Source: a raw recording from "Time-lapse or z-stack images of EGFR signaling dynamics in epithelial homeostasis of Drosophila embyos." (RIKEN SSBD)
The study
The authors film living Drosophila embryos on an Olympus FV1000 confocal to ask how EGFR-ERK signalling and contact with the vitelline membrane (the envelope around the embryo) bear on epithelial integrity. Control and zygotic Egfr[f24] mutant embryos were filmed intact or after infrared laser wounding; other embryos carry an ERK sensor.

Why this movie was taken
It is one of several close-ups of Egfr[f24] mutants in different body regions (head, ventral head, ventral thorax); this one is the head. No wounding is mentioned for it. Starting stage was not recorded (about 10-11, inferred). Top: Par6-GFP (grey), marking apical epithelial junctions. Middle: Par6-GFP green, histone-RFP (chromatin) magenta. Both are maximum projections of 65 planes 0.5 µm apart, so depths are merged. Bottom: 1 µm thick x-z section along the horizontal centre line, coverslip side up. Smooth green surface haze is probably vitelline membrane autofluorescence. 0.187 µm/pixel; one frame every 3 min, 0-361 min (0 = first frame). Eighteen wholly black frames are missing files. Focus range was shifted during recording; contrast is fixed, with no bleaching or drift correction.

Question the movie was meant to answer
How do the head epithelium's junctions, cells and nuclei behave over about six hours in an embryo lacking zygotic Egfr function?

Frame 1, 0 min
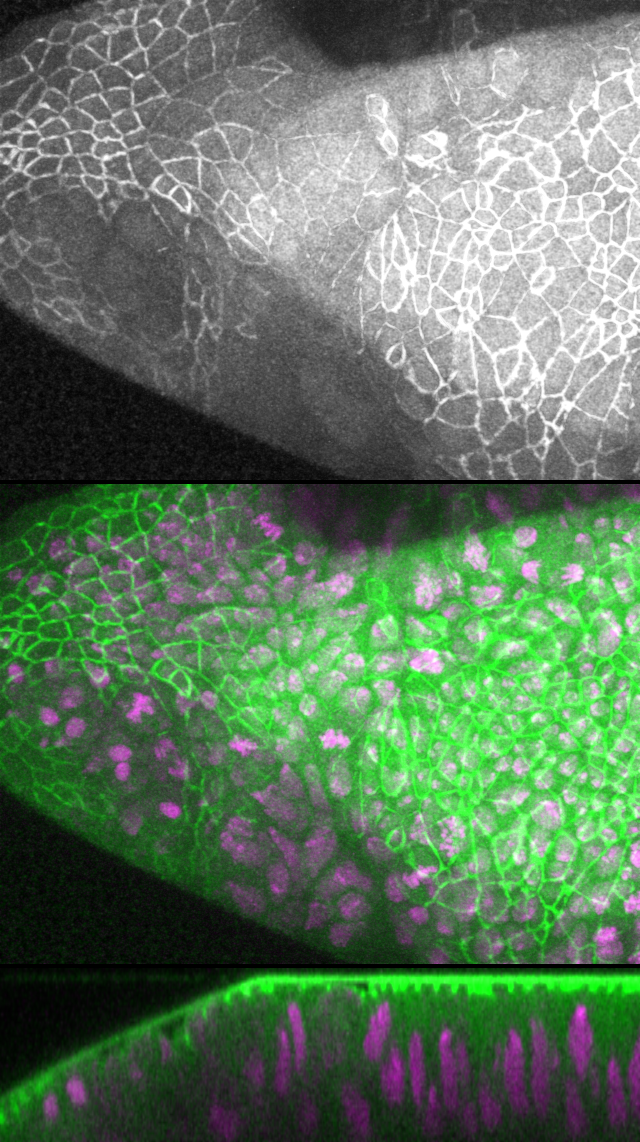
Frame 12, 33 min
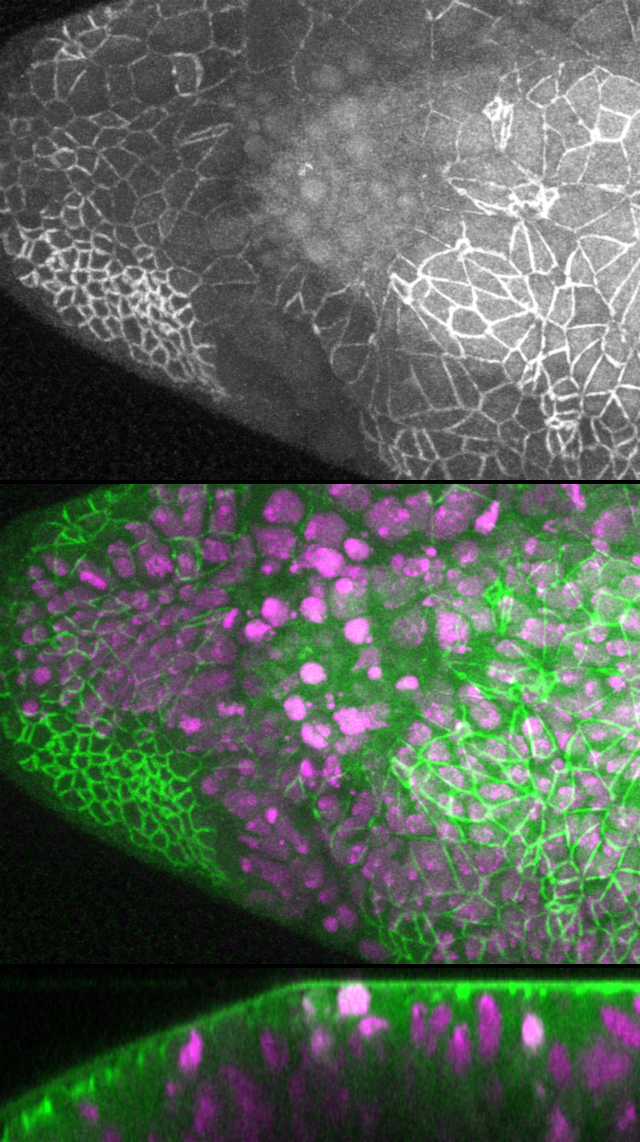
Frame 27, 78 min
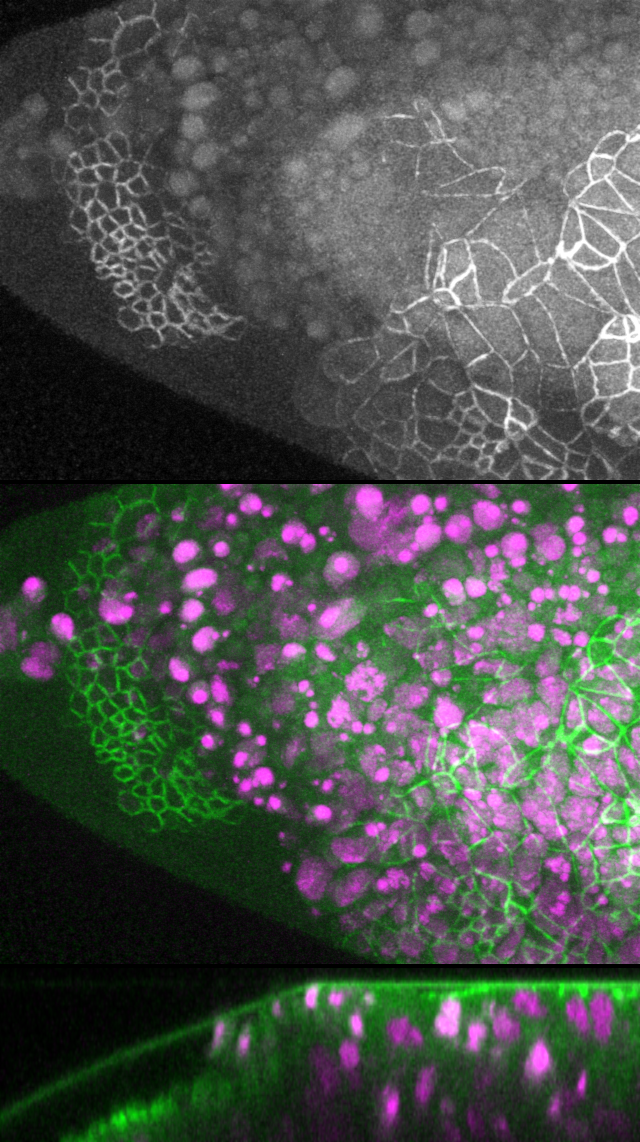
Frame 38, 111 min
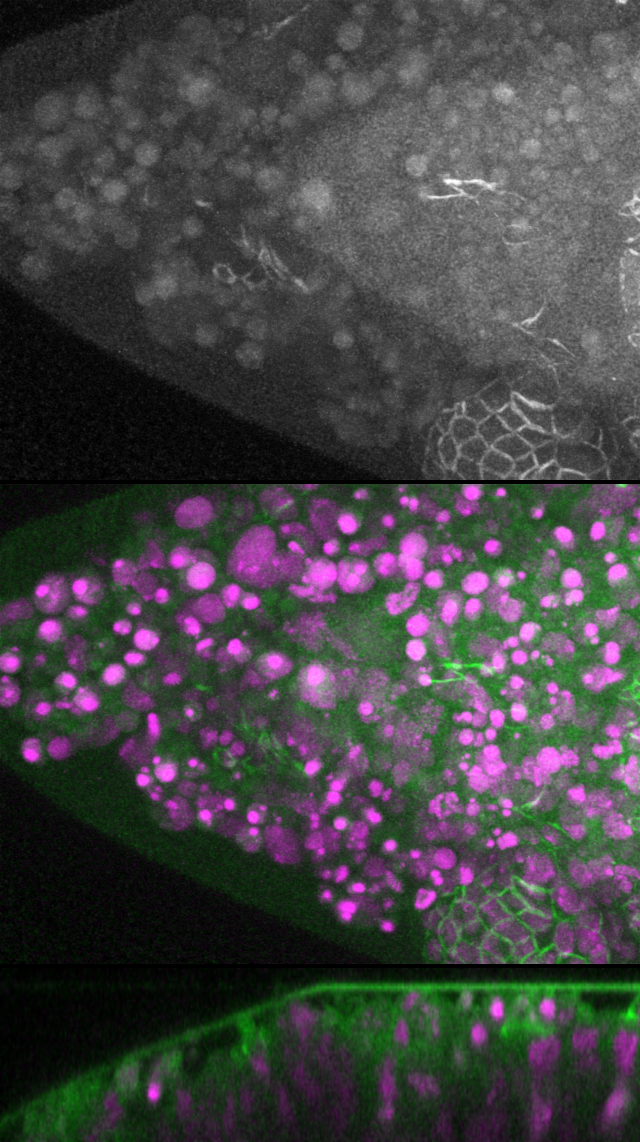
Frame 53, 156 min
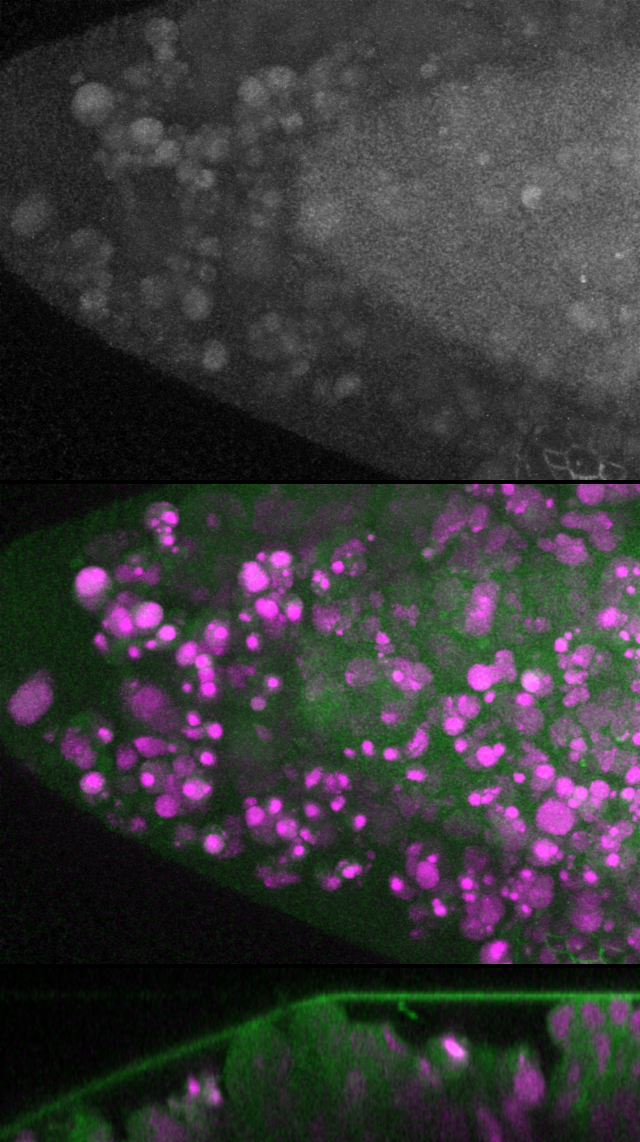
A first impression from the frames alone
Junctions open over nuclei that still look uncondensed. Seen: at 39-81 min polygons at the margin become open strands while many broad, textured nuclei lie beneath or beside them, and the compact chromatin balls are mostly farther forward. Inference: loss of adhesion or excess tension may come before death in some cells, with death following detachment, instead of apoptosis creating every hole. Merged depths could place deeper healthy nuclei beneath broken outlines, so the order is not proven.

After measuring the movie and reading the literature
Head sheet frays over nuclei not visibly dying
In one fly embryo lacking EGF receptor function, the edge of the collapsing head skin loses its junction network where most visible nuclei are not yet condensed, but these flattened images cannot show whether any single cell let go before it began to die, and the authors have already shown that cells without a death marker are shed and that blocking cell death prevents the collapse.

The decisive test, ordering junction loss against death inside one cell, cannot be run on these projections, and by-eye tracking failed. The claim kept is narrow: in one Egfr[f24] embryo the posterior margin of a head hole frays where most of the projected nuclear signal is not condensed.

That much is seen. Between about 42 and 69 min closed Par6 polygons become free-ended strands with textured nuclei below or beside them. At junction loss, sub-threshold nuclear signal exceeds condensed chromatin in 31 of 31 posterior tiles. The projection makes such a count easy to reach. It sums many layers, and in 17 x-z sections 20 of 25 textured objects in the Par6-free strip lay deep while 9 of 14 near-surface objects were bright. Nuclei under intact Par6 are normally deep as well, and bright ones lie among them (16 of 38), so merging depths could create the impression or hide its opposite.

The reader's statement that condensed balls are mostly farther forward fails after about 57 min: condensed chromatin in the posterior field rises from 1.9% at 33 min to 5.6% at 66 min. It is in excess before loss in 22 of 27 tiles against tiles that keep their junctions, and does not rise more afterwards (12 of 27). Here, neighbourhoods contain dying nuclei before they fray.

The sister movies disagree. In the thorax the prior excess is absent or reversed (17 of 47 at threshold 200), in the ventral head absent (45 of 100), and condensation rises after loss more than in retained tiles (31 of 47; 68 of 100). That would suit detachment before death, or shed debris gathering over torn areas; drift is also large there. No general order can be claimed from three mutant embryos, and no control was available.

The source paper, PMC10108703, already covers most of the biology. It reports apical extrusion of apoptotic and non-apoptotic cells, mixed cDcp1-positive and -negative clusters, E-cadherin gaps, and no tissue disintegration in Egfr; Df(3L)H99 double mutants (n=4). Death is therefore needed for the collapse as a whole, close to the reader's refutation condition. This does not require each detaching cell to be dying first, since negative cells are shed too.

My reading is an apoptosis-dependent collapse of a weakly adhering sheet that carries along cells at different stages (about 65%). Cause and mechanism are inferred from the paper, not seen here. What remains new is a description of margin fraying with contradictory timing between fields. The idea that detachment itself kills some cells is neither shown nor excluded (15%). Live caspase imaging in the original z-stacks would settle it.

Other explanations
1. Projection overlap: textured nuclei are deeper cells under already dying surface cells (about 50% as the main source of the impression). FOR: Par6-free strip, 20 of 25 textured objects deep, 9 of 14 near-surface objects bright. AGAINST: nuclei beneath intact Par6 are normally deep too (38 of 41 objects), so a deep textured nucleus may belong to the exposed cell. This withdraws my earlier uncounted statement that many had no bright body above.

2. Cells losing Par6 already have active caspase before visible condensation (about 35% for most cells; not exclusive). FOR: condensation is late (established knowledge); prior condensed excess in 22 of 27 tiles. AGAINST: cDcp1-negative extruded cells in the paper, which fixed staining cannot follow forward.

3. Detachment first, then death, in some margin cells (about 18%). FOR: condensation rises after loss more than in retained tiles in thorax (58 of 86, 30 px) and ventral head (68 of 100). AGAINST: not in this field (12 of 27); accumulating debris explains it equally.

4. Adhesion or tension failure wholly independent of apoptosis as cause of collapse (about 5%). AGAINST: H99 double mutant.

5. Bleaching, focus or sinking (under 10% at the posterior margin). The anterior patch does sink and its tiles were excluded.

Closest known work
Nearest: PMC10108703 (opened), the source paper. Same: mutant, head, shedding of cDcp1-positive and -negative cells, death block. Left as new: only the live description of late margin fraying with conflicting tile-level order; no established mechanism.
PMC6231689 (opened by passages): most if not all epidermal cells need EGFR to keep hid low, and its prosurvival activity works largely by repressing hid. Same: death-first cause. Differs: no extrusion passage returned.
PMC3605435 (opened by passages): its introduction says crb loss breaks tissue integrity, followed by apoptosis. Same: proposed order. Differs: polarity mutant.
PMC11472926 (not opened; abstract opening): reduced endocytosis and EGFR signalling with clustered apoptosis in pupal larval epidermal cells. Different tissue.
PMC9233712 (not opened; abstract opening): caspase-linked microtubule disassembly initiates extrusion in pupal notum. Bears on rival 2.

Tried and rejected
First tile analysis without drift correction (39 of 48 posterior tiles with >5% condensed before loss) is biased towards 'before' and was replaced by time-matched comparison. Anterior-patch tiles (condensed at or after loss in 19 of 36, never in 11) favour detachment first but were set aside because that tissue sinks from the imaged depth. Middle-region tiles: prior excess 7 of 10, later rise greater 7 of 10, too few to decide. X-z kymograph too jittery to track nuclei. By-eye tracking unreliable with 3-min steps and black frames. Condensed is a brightness threshold, not a caspase readout; thresholds 200 and 225 and two tile sizes were run. In the thorax the prior-excess p-value changes with them (0.33 to 0.002, always opposite in sign); the posterior result keeps its sign.

